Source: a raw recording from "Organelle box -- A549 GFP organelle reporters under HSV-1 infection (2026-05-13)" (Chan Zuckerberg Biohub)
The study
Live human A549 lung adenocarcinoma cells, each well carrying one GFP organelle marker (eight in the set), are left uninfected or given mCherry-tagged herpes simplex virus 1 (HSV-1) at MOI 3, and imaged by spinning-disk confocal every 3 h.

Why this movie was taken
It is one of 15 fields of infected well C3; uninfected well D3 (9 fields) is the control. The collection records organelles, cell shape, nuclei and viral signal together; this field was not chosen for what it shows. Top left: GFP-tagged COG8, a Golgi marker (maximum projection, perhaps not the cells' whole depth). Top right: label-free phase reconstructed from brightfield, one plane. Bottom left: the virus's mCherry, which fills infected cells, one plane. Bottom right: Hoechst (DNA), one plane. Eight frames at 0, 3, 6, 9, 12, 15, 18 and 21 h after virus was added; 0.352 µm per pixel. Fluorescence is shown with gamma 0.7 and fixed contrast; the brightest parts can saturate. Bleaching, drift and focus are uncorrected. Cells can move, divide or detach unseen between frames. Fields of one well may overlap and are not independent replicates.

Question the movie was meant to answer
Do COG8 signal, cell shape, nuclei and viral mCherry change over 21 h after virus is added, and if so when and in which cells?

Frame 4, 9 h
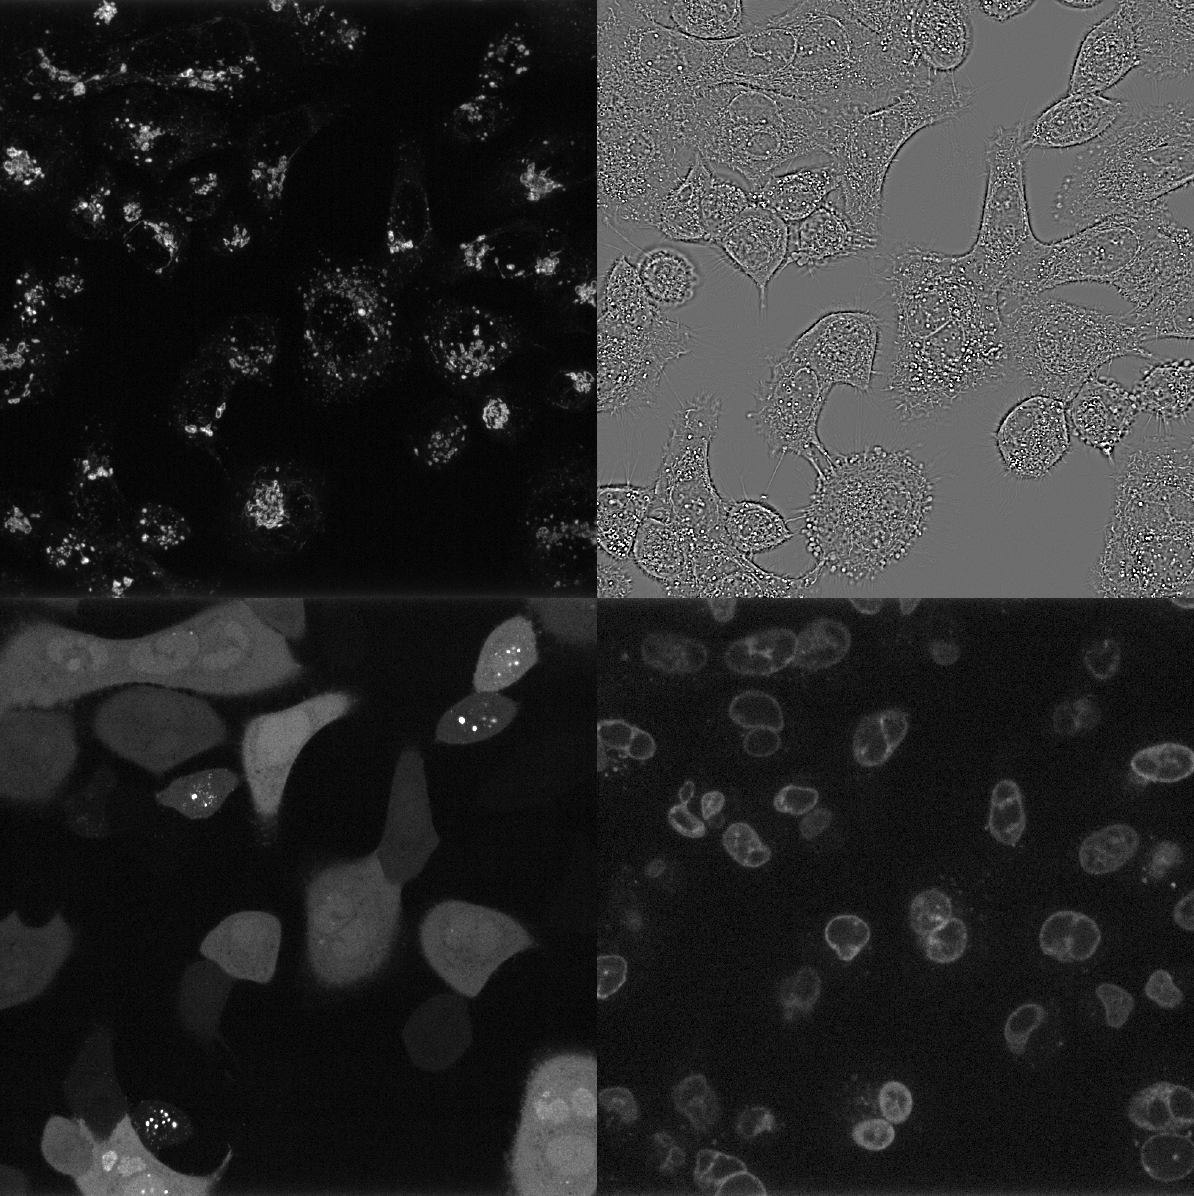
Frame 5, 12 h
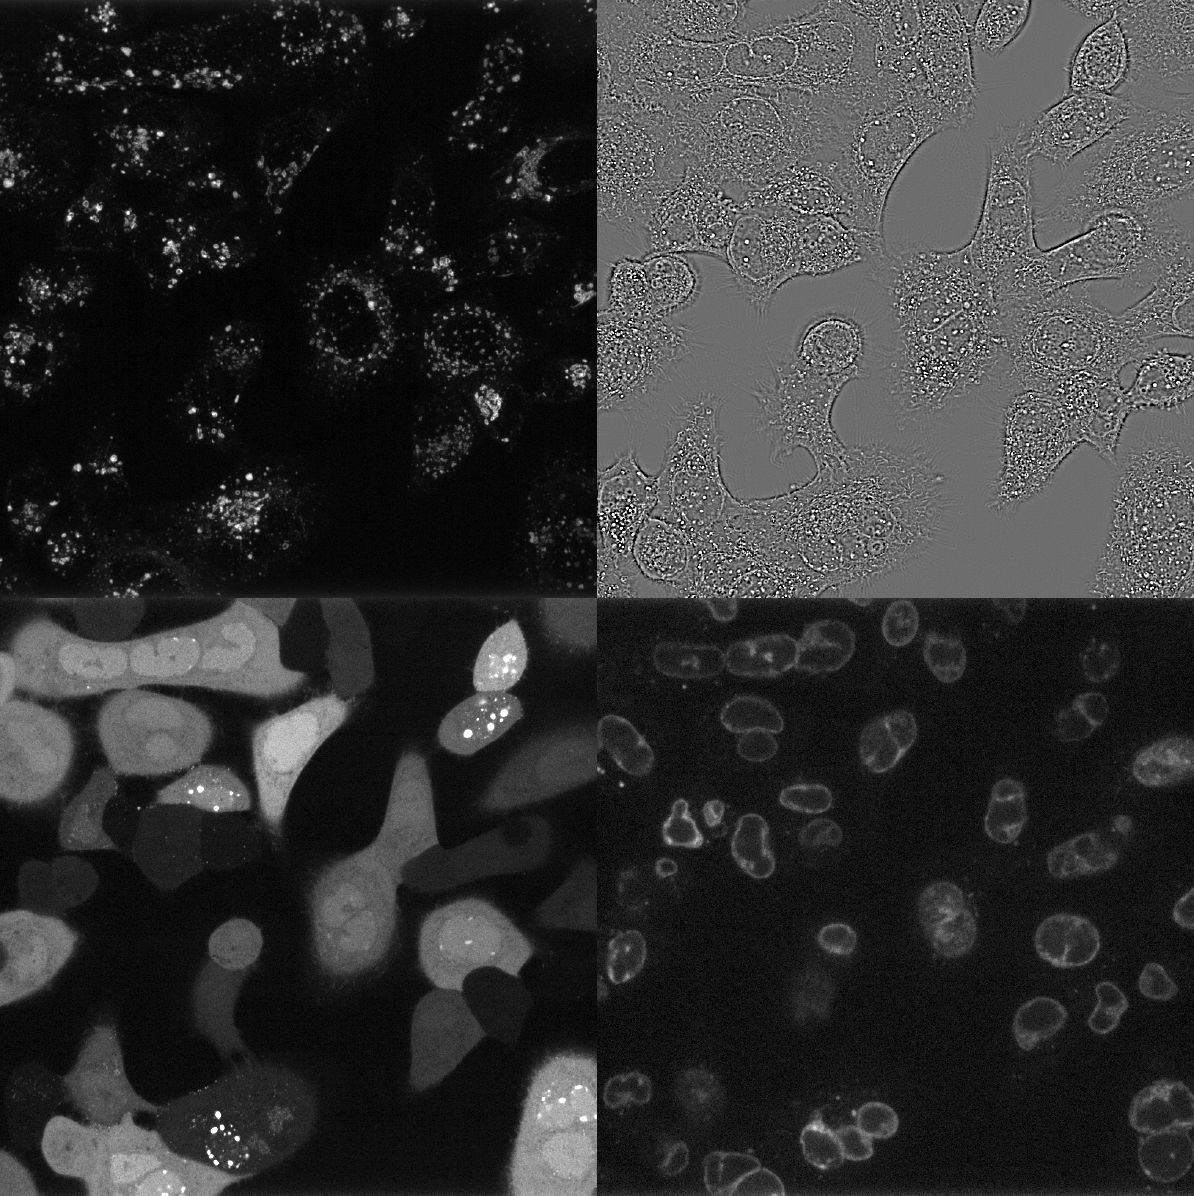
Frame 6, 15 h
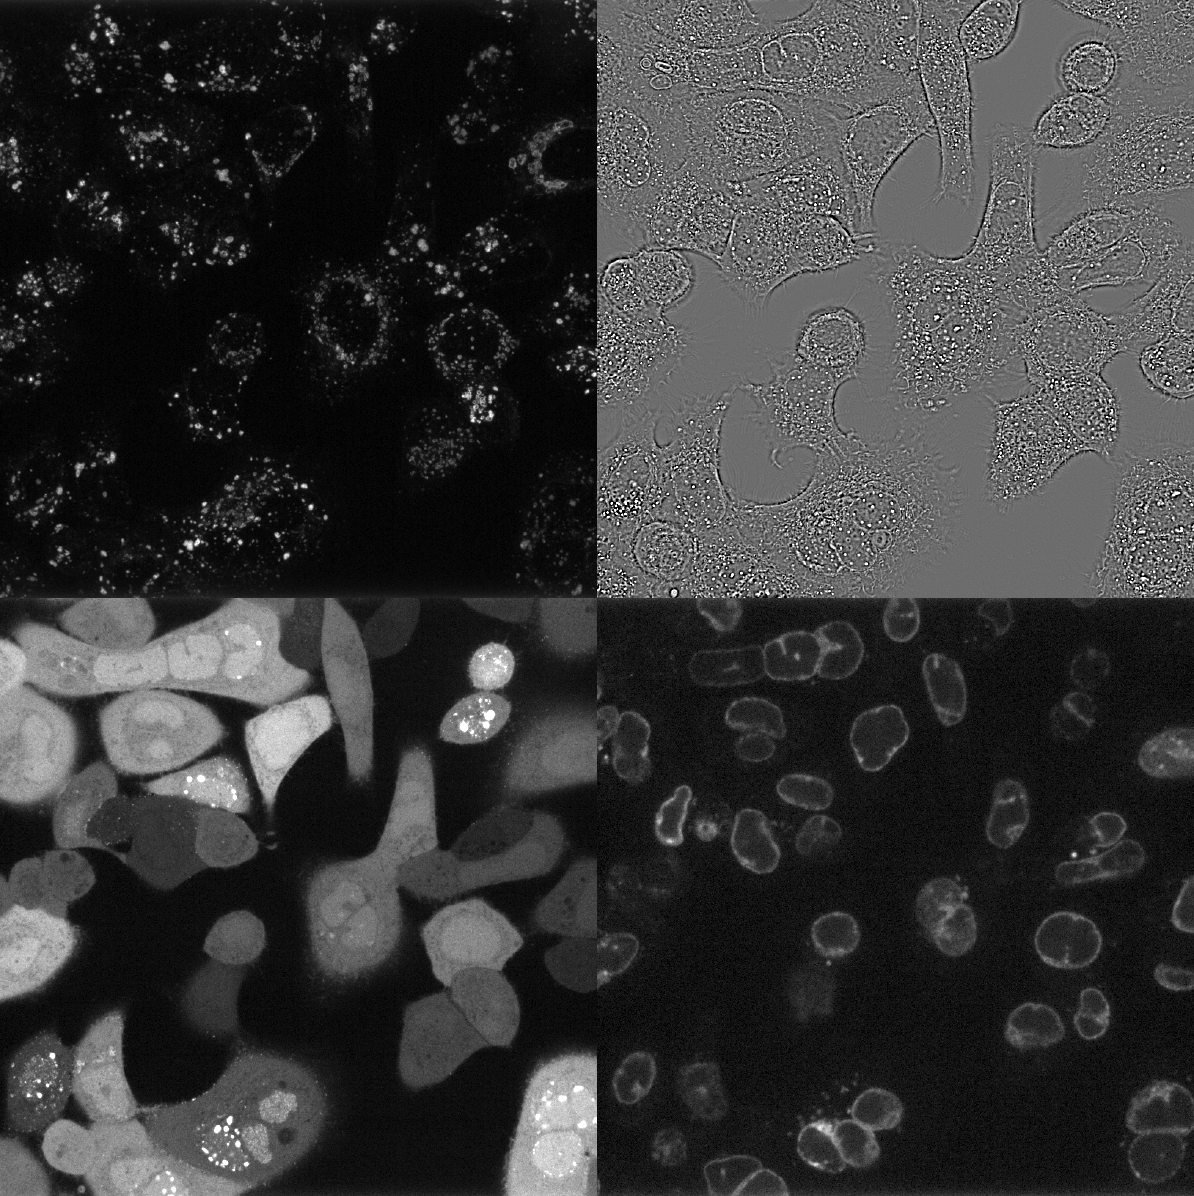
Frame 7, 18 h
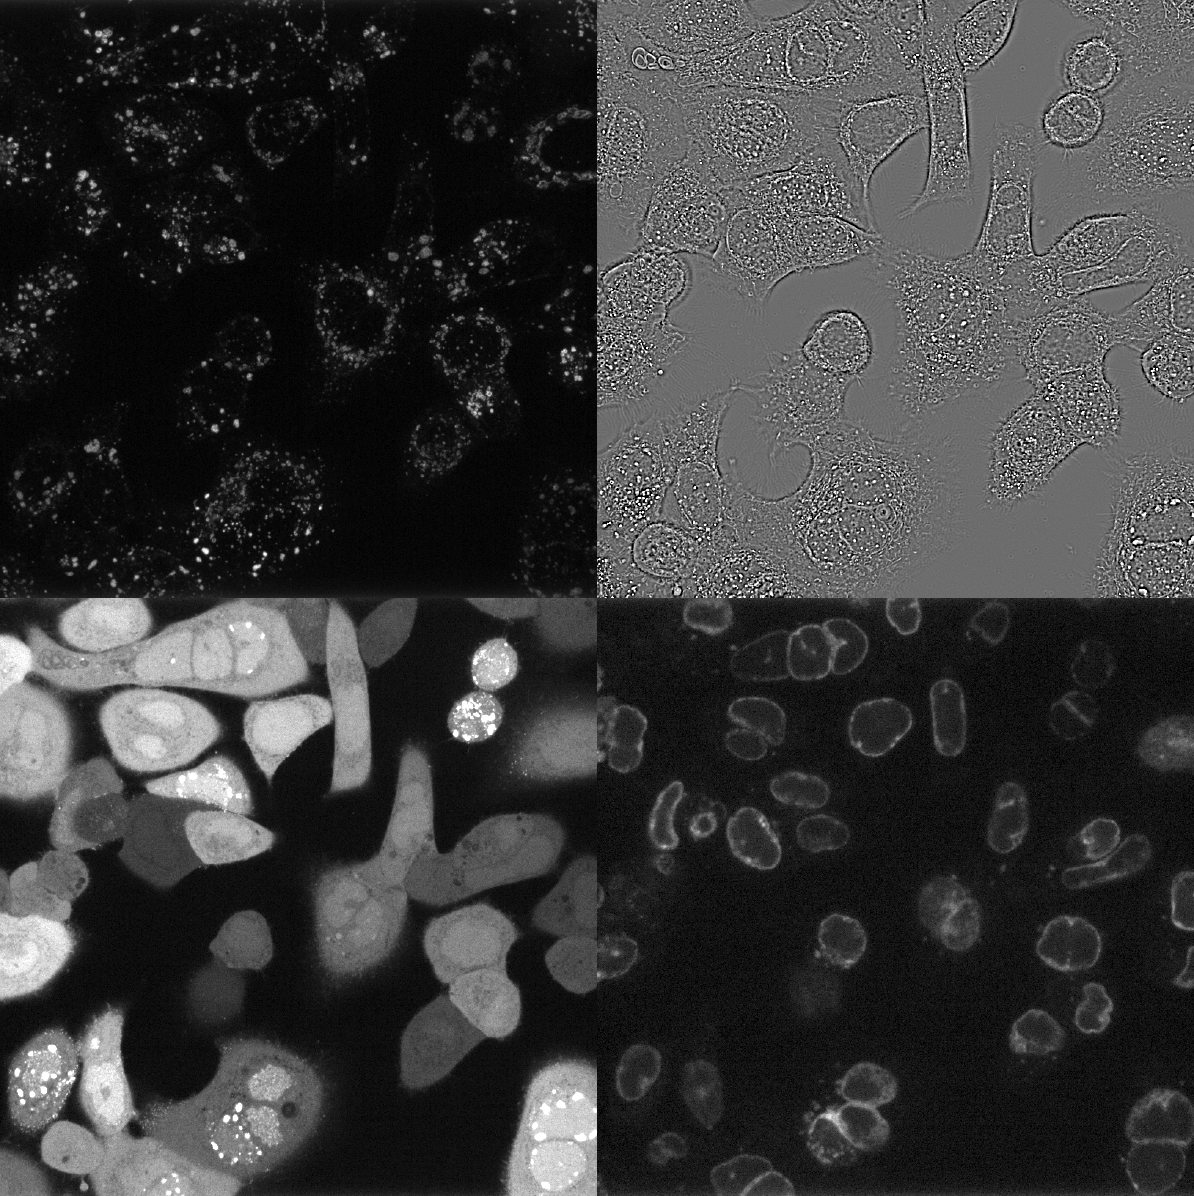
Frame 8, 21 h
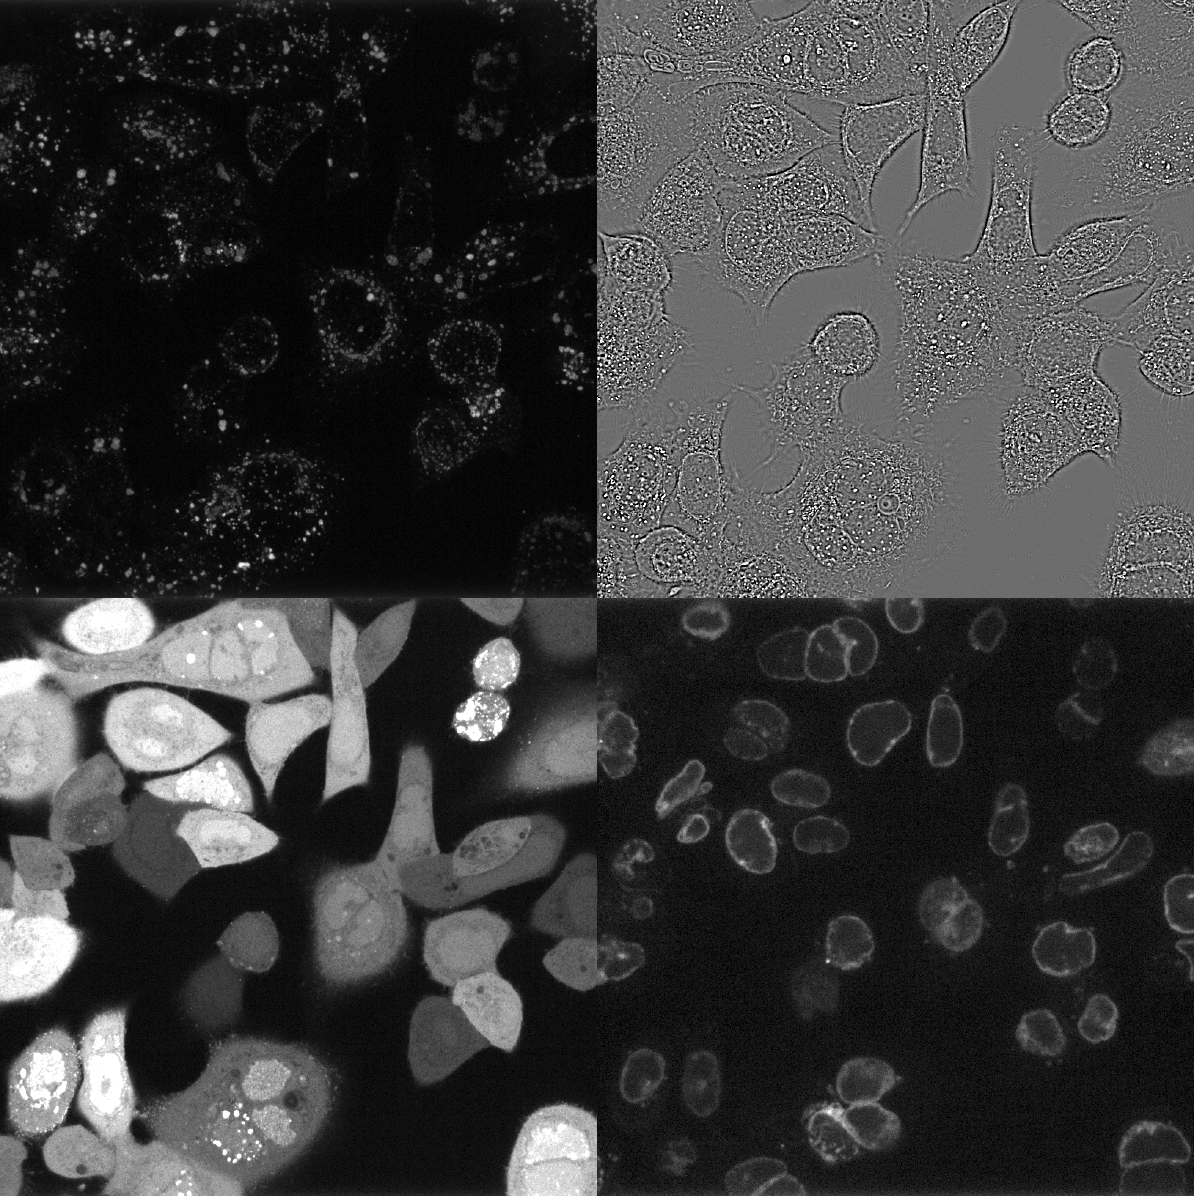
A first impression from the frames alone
Infected cells show two lasting mCherry patterns: bright discrete nuclear bodies or smooth filling of cleared chambers. Seen: some cells show very bright spots over the nucleus while their diffuse mCherry is still weak. Others, including many early and strong expressers, fill smoothly. The pattern largely persists in cells that can be followed: spots enlarge or multiply but rarely give way to smooth filling. Spots that appear at or near first detection cannot simply be the endpoint of high expression. Established: some fluorescent HSV-1 structural-protein fusions form nuclear assemblies, but the tagged protein here is not specified. Inference: infection may branch early, for example into assembly or aggregation of viral protein versus a soluble pool, set by cell-cycle stage, genome number or abortive assembly.

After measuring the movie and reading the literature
Viral protein clumps in some nuclei, not others
In four fields of herpes-infected lung cells the red viral label forms bright lumps in about a quarter to two thirds of labelled nuclei at 12 h and spreads evenly in the rest; most tracked nuclei keep their pattern, but the patterns are graded and sometimes switch, and they resemble the already known clumping of tagged herpes capsid protein.

What could not be tested comes first: the tag is unnamed, there is one mCherry plane, 3 h sampling and one infected well. The cause is therefore inferred, and a test for control by each nucleus came out mostly against it.

Seen. Infected A549 nuclei carry either bright compact mCherry bodies or smoother filling. The bodies are real: they rise from about zero to 266-538 spots per panel in four of four infected fields and stay at 0-2 in two uninfected ones, and do not follow COG8. Most lie inside the Hoechst ring, but one lower-left cell also has them outside. At 12 h, 13/39, 10/32, 17/27 and 7/27 mCherry+ nuclei are spotted; bodies can appear while diffuse signal is weak.

The pattern is sticky, not fixed. 27/34 nuclei spotted at onset ended spotted and 52/57 smooth ones ended smooth; against that, 48/405 three-hour steps switch class, and graded forms exist. Focus shifts, saturation and segmentation errors contribute to switches. Early expressers are not preferentially smooth: 14/24 were spotted at some time. Onset, diffuse level and starting nuclear area showed no link with class.

The 'large bottom cell' was misread. At 9 h it is a small spotted infected cell beside a binucleate cell without mCherry; by 12 h they appear fused. The donor nucleus keeps coarse bodies to 21 h while the acceptor nuclei fill finely, peak contrast 2.7 against 1.2 at 15 h. This is one event, and the donor was infected earlier. It also differs only in degree: the detector calls all three nuclei spotted, and the donor's spot fraction falls from 0.66 to 0.16 as diffuse signal rises. Across 13 multinucleate cells, 9 had nuclei of one class and 4 did not, one marginally; independent nuclei would match in about 6. Sharing a cell therefore tends to go with sharing a pattern.

Inferred. The likeliest cause is aggregation of a tagged structural, probably capsid, protein. Nagel et al. (PMC3432071) reported single, grainy and aggregated VP26 nuclei in mixed proportions from 6 h, with aggregates that often lack capsids; a review (PMC4664988) calls such 'assemblons' dead ends. Against this, red VP26 aggregated least in that study. Replication compartments fit the textured chambers better than the compact bodies.

What is left as new is modest: live following of the pattern in individual nuclei of one well. Naming the tag, z-stacks, faster imaging and VP5/ICP8 staining would settle the rest.

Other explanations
1. Two stable fates: for, 79/91 tracks keep their class. Against, intermediates, 48/405 switches, no predictor found. 12%.
2. Replication compartments marked by an mCherry replication or regulatory protein: for, textured chambers fill Hoechst-cleared space. Against, compact bodies are brighter than and coexist with filled chambers. 15% for the bodies.
3. Stage of one time course: some nuclei are spotted at onset, 52/57 initially smooth ones stay smooth at similar levels. 10% as sole cause.
4. Single plane: a smooth nucleus may have spots out of plane. Cannot make the bodies, but can make false 'smooth' calls and switches. Under 5% as sole cause, not excluded as a contributor.
5. Autofluorescence or bleed-through: under 2%.
6. Nucleus-by-nucleus control: came out mostly against. By fixed criterion at 15 h, 9 of 13 multinucleate cells have nuclei of the same class and 4 of 13 unlike (one marginal, spot fraction 0.011); independent nuclei at the same rate would give about 6 of 13 alike (my arithmetic). Nuclei of one cell thus tend to match.
7. Bottom cell is overlap, not fusion: 15%; mCherry and phase boundaries are gone at 12 h.

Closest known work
PMC3432071 (Nagel 2012, opened), the nearest: same, fluorescent VP26 HSV-1 gives none/single/grainy/aggregate nuclei as a mixed population, dependent on tag, cell type and time; aggregates hold capsid proteins, often no capsids. Differs: classified in fixed Vero cells; no tracking of class per nucleus in the passages read.
PMC4664988 (review, passages opened): 'assemblons' as dead-end capsid-protein aggregates depending on tag dimerisation and expression; no per-nucleus persistence in passages read.
PMC6570482 (passages opened): heterogeneous nuclear pattern of tagged ICP4, but a stage sequence of diffuse, foci, cytoplasmic.
PMC8673650 and PMC3394720: openings only.
Left as new: following the pattern of individual nuclei live (27/34 and 52/57 keep it). Searches on fused cells found no match, but were limited.

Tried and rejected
Nucleus-autonomy test on 13 multinucleate cells, hand ellipses: mostly against (9 alike, 4 unlike). The same test classed all three nuclei of the fused cell as spotted, because it also flags grain; the donor differs in degree only (peak contrast 2.7 vs 1.2 at 15 h; spot fraction 0.27 vs 0.04-0.05). The donor's own spot fraction fell 0.66, 0.51, 0.27, 0.18, 0.16 from 9 to 21 h as diffuse signal rose; saturation (5-11%) makes these lower bounds.
Spot criteria: one undercounted; a looser one flagged 38/310 uninfected nucleus-frames; the final criterion needs mCherry above threshold and a minimum excess. It still flags a few of the rare uninfected objects above the mCherry threshold (8 of 15 over all frames), which the whole-panel count shows to be about one bright object per field.
No link with class: onset (Fisher p=0.25, looser criterion), diffuse level (p=0.30, 0.10), starting nuclear area (p=0.98). Nuclei of one well, so p values are only indicative.
Automatic segmentation splits or merges touching nuclei. Nuclei with over 30% saturated pixels were left out of transitions. 4 of 15 infected fields examined.
Could processing make it? mCherry is a single slice, not a projection or average, so bodies are not projection artefacts; but focus shifts, 3 h gaps, gamma, downscaling and saturation can hide spots or create switches. Gamma was inverted before measuring; saturation cannot be.

